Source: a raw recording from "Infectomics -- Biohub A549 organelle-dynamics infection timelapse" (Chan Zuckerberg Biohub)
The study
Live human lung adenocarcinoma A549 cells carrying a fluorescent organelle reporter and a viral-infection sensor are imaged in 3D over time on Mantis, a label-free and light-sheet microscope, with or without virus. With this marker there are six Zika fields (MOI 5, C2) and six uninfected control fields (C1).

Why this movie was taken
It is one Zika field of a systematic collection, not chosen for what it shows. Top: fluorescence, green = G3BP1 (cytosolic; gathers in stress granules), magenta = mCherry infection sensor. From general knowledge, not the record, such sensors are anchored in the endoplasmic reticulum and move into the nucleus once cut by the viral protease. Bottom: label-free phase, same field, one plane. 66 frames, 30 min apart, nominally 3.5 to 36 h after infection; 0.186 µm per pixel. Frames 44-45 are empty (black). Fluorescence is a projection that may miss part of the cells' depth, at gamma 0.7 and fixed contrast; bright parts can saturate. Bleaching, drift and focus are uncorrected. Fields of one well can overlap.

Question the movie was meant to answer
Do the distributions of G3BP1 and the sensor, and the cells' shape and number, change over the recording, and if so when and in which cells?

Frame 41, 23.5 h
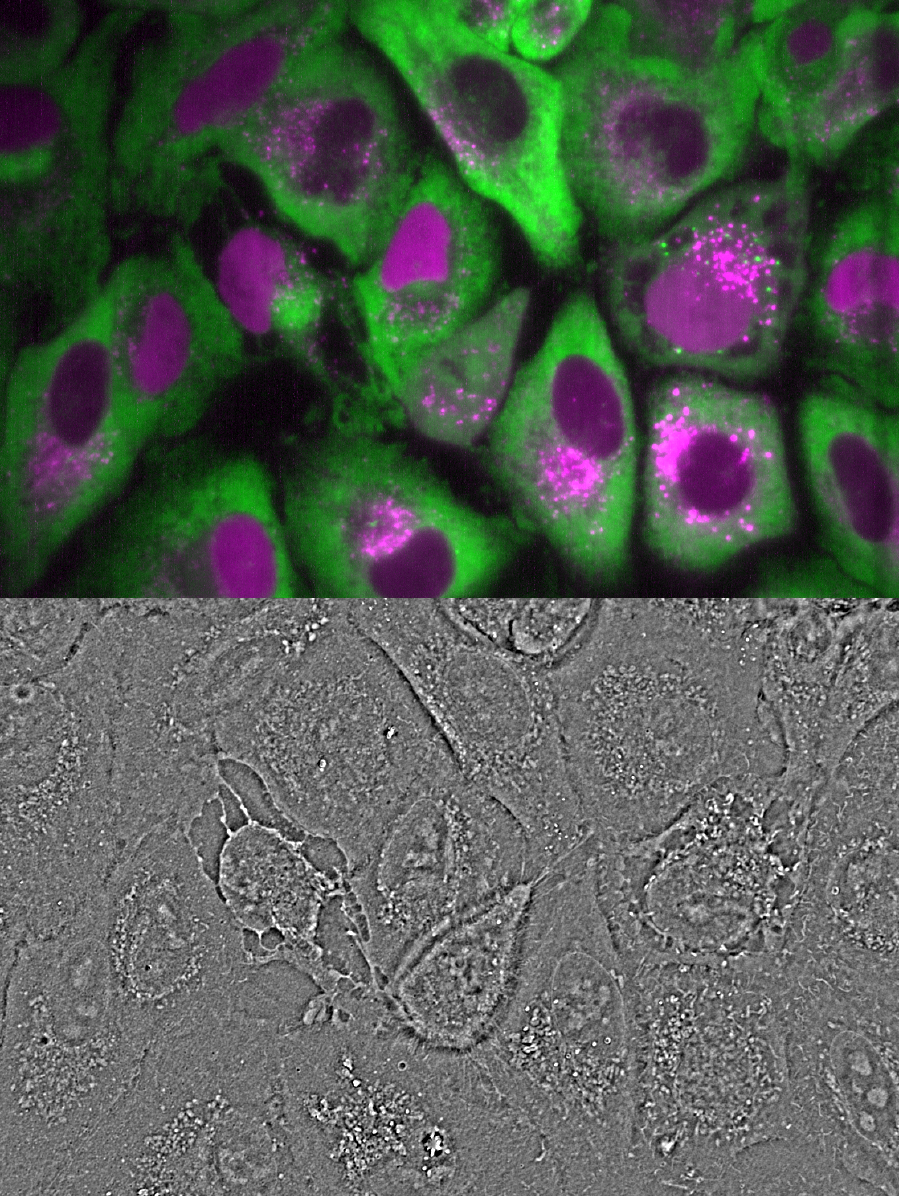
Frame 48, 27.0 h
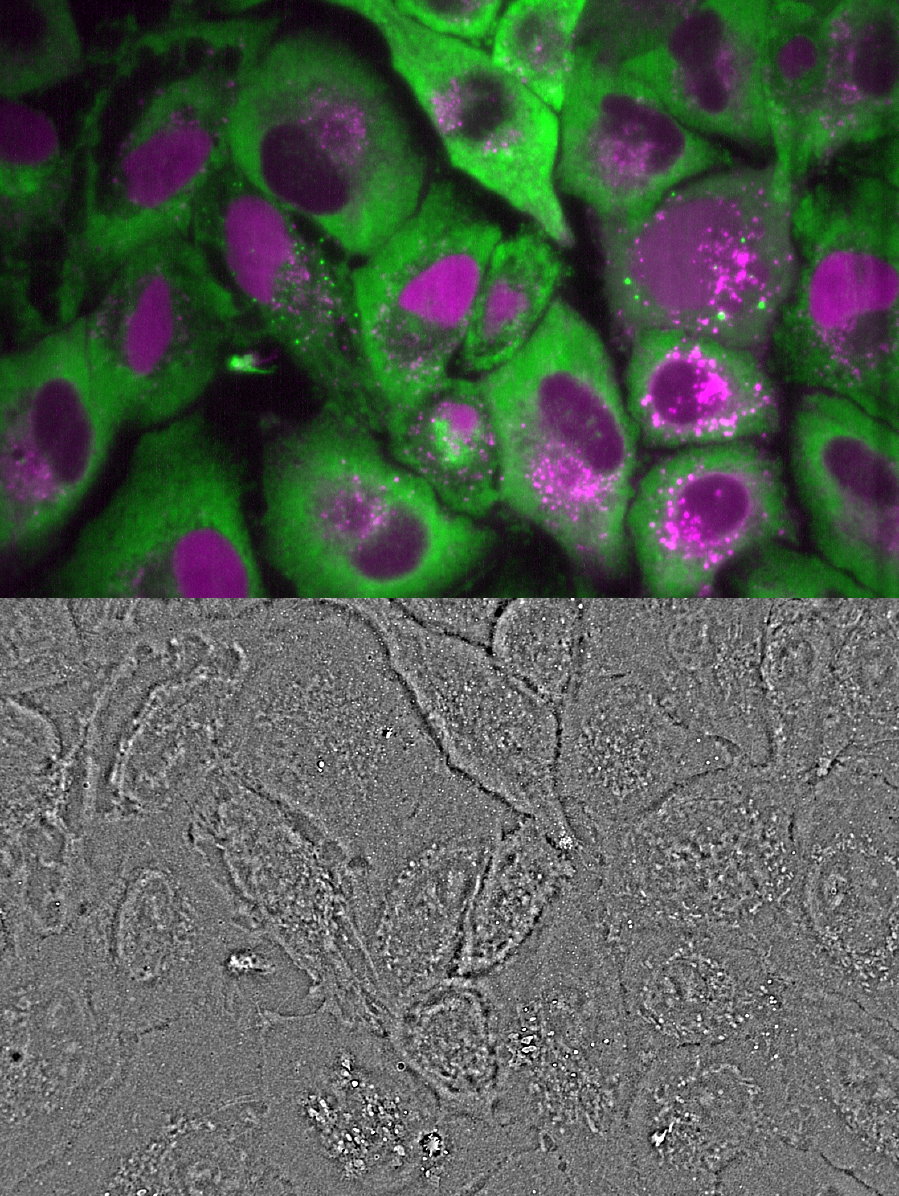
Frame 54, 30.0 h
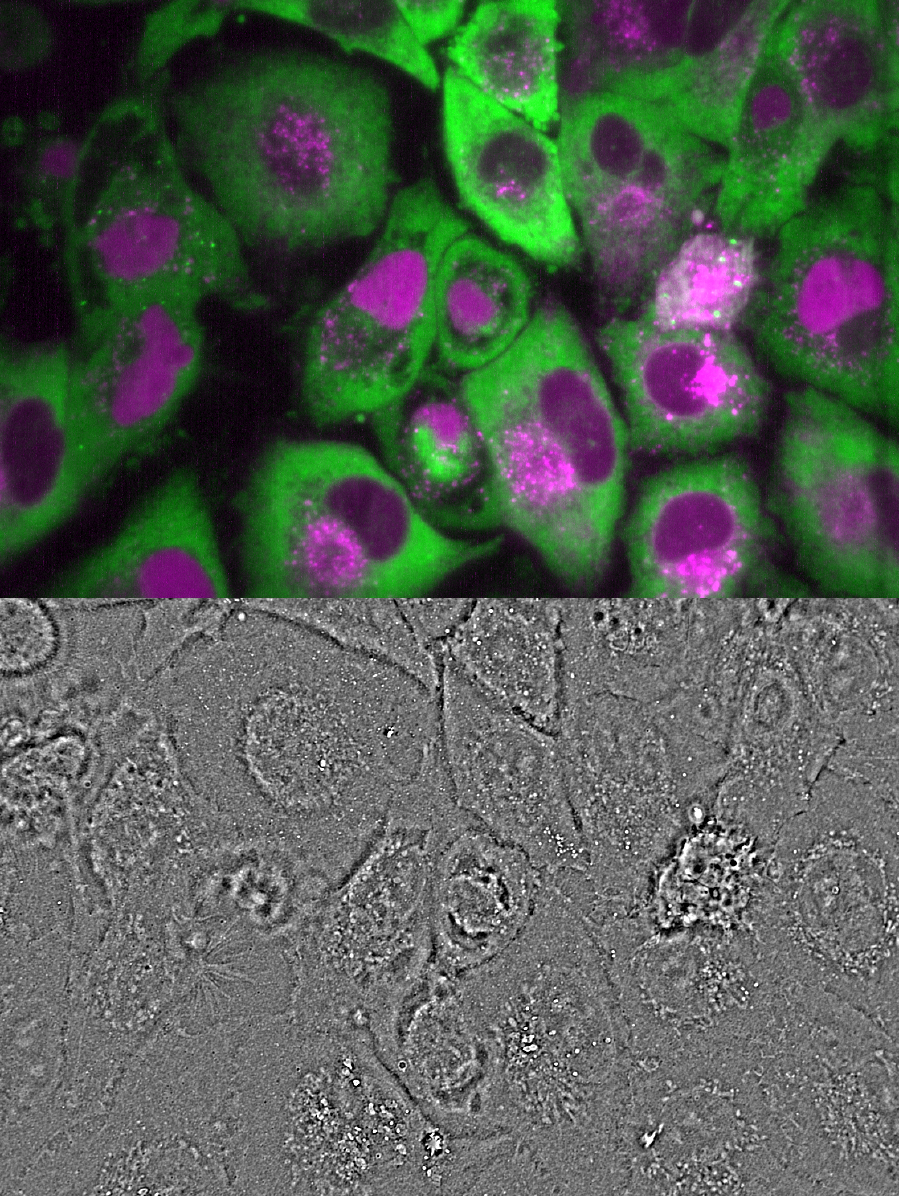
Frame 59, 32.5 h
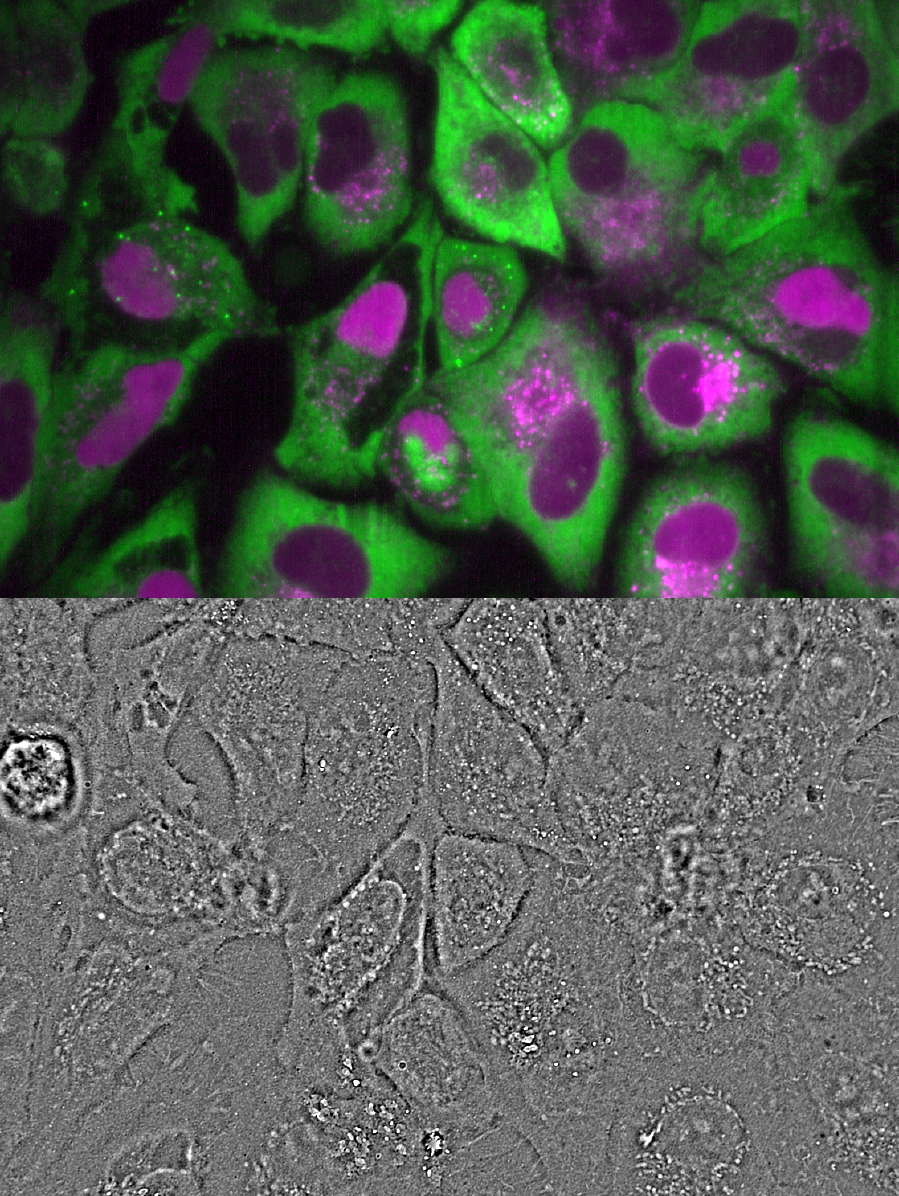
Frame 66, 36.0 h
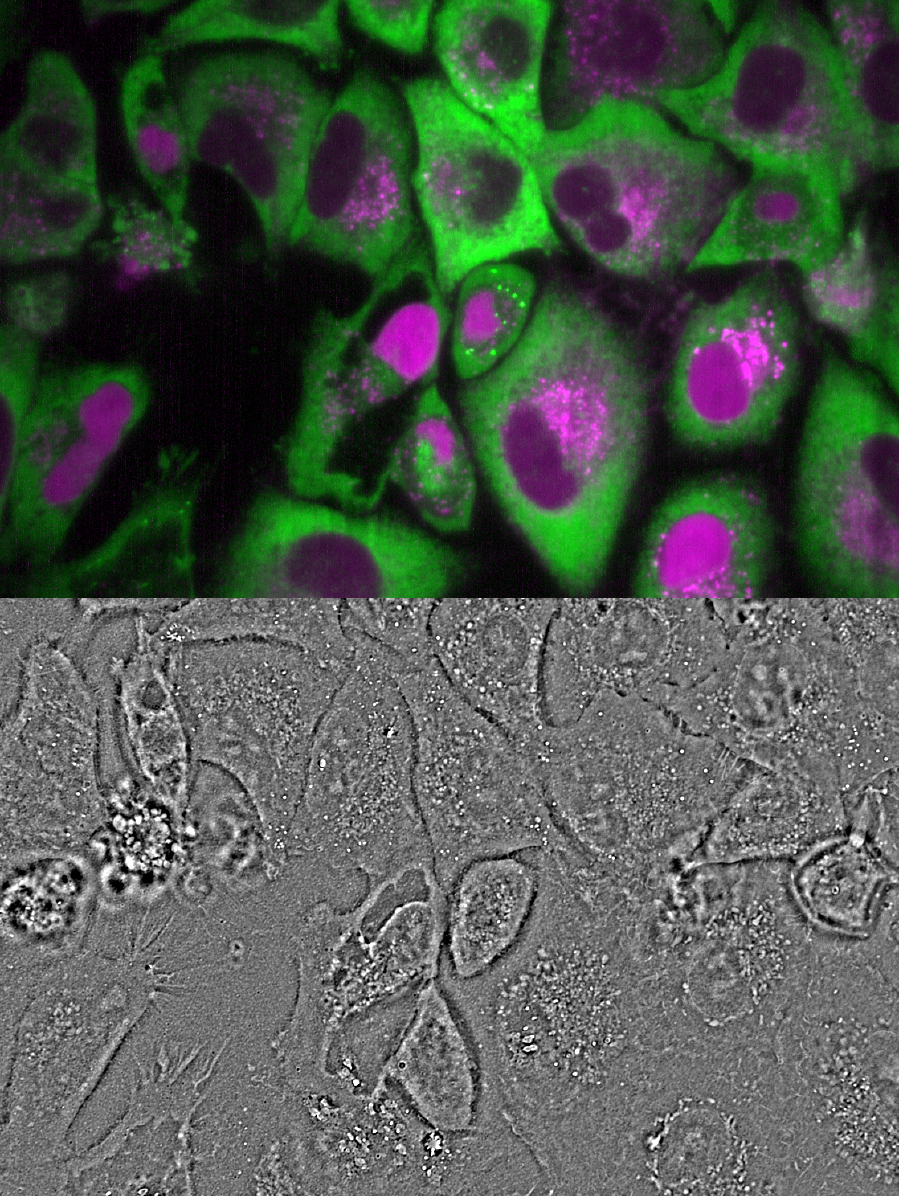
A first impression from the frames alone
Sisters from one infected mother adopt opposite G3BP1 states: scattered dots versus one perinuclear patch. Seen in frames: after the 24.5 h division both daughters keep nuclear sensor and open then close cavities. The lower holds a single streaky G3BP1 patch against its nucleus from about 26 h to 36 h without obvious scattered dots. The upper has no comparable patch but gains many small dots at 32 h. Inference: patch and dots may be alternative uses of G3BP1, with capture at replication sites limiting condensation elsewhere, or unequal inheritance of replication compartments could decide. Against strict exclusivity, the left cell with scattered dots later gained a patch.

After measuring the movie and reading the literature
Sister cells differ, but patch and dots overlap
Two sister cells from one Zika-infected mother did show different arrangements of the stress-granule protein G3BP1 (a large patch by the nucleus in one, scattered dots in the other), but the dotted sister also had a small patch, and of seven patch-bearing cells followed, three had their patch replaced by dots, three showed both together and only one kept a patch without dots, so the two are not exclusive fates.

What could not be tested comes first: nothing here identifies the patch, the dots or their cause. There is no RNA, NS3 or ER stain, no inert cytosolic marker and no perturbation, and sensor was not checked in the field_C_2_001001 cells. Anticorrelation over all cells, the reader's own refutation test, was not run.

What is seen: a mother with nuclear sensor and no visible G3BP1 patch divides at frames 40-43. At the next usable frame the lower daughter has a patch in a dent of its nucleus. It reaches 89 um2 and 4.9 times the cell median at frame 52 and shrinks to 35 um2 by frame 66, with 0-2 dot detections at frames 55-66. The upper daughter makes 20 sharp dots at frame 58. Both open and close cavities. The contrast is real in this one pair.

It is not a clean opposition. The upper daughter has a small perinuclear crescent at about frames 52-61, overlapping its first dots. Its dots almost vanish at 60-62 and return at 63; a neighbour shows dots at 60-62, so general defocus does not explain the gap.

I followed seven patch-bearing cells, chosen by eye. Three lose the patch and gain dots: the main left cell, and two cells of field_C_2_001001. Three show both together, two of them with dots first. One, the lower daughter, keeps a patch without convincing dots for 10 h. That last cell fits the reader's idea of capture, and dots often occur where no patch is seen. Strict exclusivity is refuted; graded competition and unequal inheritance remain open. No patch was seen in two control movies, which are a single well.

Of the three replacements, only one is in consecutive frames (51 to 53); two span the empty frames. All three cells then disintegrate within 1-3.5 h, so the change may belong to dying. Green falls about 40% in the patch region, but cell totals were not measured, so transfer into dots is not shown. Projection could hide dots behind a bright patch or miss depth, and it could brighten thick cytoplasm; it does not readily produce sharp dots confined to single cells.

My inference is that the patch is G3BP1 at perinuclear replication membrane. Williams et al., the nearest paper opened, show G3BP1 with Zika replication markers in fixed cells. The dots may be RNase L bodies, usual in wild-type A549 given dsRNA, and RNase L can shrink preformed granules live. What is left as new is the order of events in three living cells. Live G3BP1 in RNase L- and PKR-knockout A549, with later staining of tracked cells, would test the cause.

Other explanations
1. Patch captures G3BP1 and limits dots (reader; about 20%). For: lower daughter, large patch and almost no dots; dots appear as the patch goes in 3 of 7. Against: both together in 3 of 7; the upper daughter has no clear dots for hours with only a small crescent. Strict exclusivity is refuted; graded competition is untested because the anticorrelation test was not done.
2. Unequal inheritance of replication compartments (about 10%). For: the lower daughter holds most of the bright mCherry puncta at 43-46 and has the patch by frame 46. Against: one pair; no patch in the mother; the puncta are not shown to be replication sites.
3. A dying-cell rearrangement explains the break-up (about 5% as the whole account, larger for the break-up alone). For: 3 of 3 converting cells disintegrate soon after. Against: the upper daughter and the 001001 right cell carry dots for hours alive.
4. Thick juxtanuclear cytoplasm or projection (about 7%). For: projection, no inert marker. Against: sharp edge, 2-5x median, persists after the cavities close, none seen in controls.
5. Focus or sampling makes dots come and go (about 3%). For: main frames 56-57 look softer than 58. Against: neighbouring lower-left cell shows dots at 56-57 and 60-62, when the upper daughter has few.
Stress granules versus RNase L bodies: cannot be separated; published wild-type A549 make the latter on dsRNA.

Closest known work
Nearest, PMC6613768 (opened, passages): Zika, Huh7, fixed. Same: G3BP1 diffuse in mock cells, strongly colocalised with replication markers in infected cells; about 10% of infected cells have stress-granule foci (TIA-1). Differs: no time course of one cell, no patch-to-dot change, no sisters.
PMC7008361 (opened, passages): live, preformed stress granules shrink to RNase L-body size after poly(I:C). Differs: drug-made granules, no virus, no perinuclear patch.
PMC10830107 (opened, parts): A549 with flaviviruses; abstract links G3BP1-dependent viral RNA condensation to disruption of replication organelles. Differs: no such live tracking in the parts read.
PMC12282152 (abstract only): arterivirus recruits G3BP1 to replication sites. PMC11234502 (abstract only): review of antiviral condensates.
Left as new after these: only the live order of events in single cells of Zika fields, 3 cells.

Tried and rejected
First ROIs (ellipses) were misplaced and counted texture as dots; replaced by polygons and discs. Upper-daughter patch area rejected (picks the rim). Small 'patch' readings in main left at 47-49 (2-6 um2); the frame-49 overlay puts that one at the ROI edge. The dot detector compares with local background, so dots lying inside a bright patch, as in the lower daughter, could be missed. Overlap correlation gave only minimum-overlap matches and decides nothing. Whole-field counts include debris and texture and are crude. No calls remained on re-check for: sensor in 001001 cells, anticorrelation over all cells, whole-cell G3BP1 totals, a focus measure, or other sister pairs. Two further decoded folders were present; I used only the five I opened.

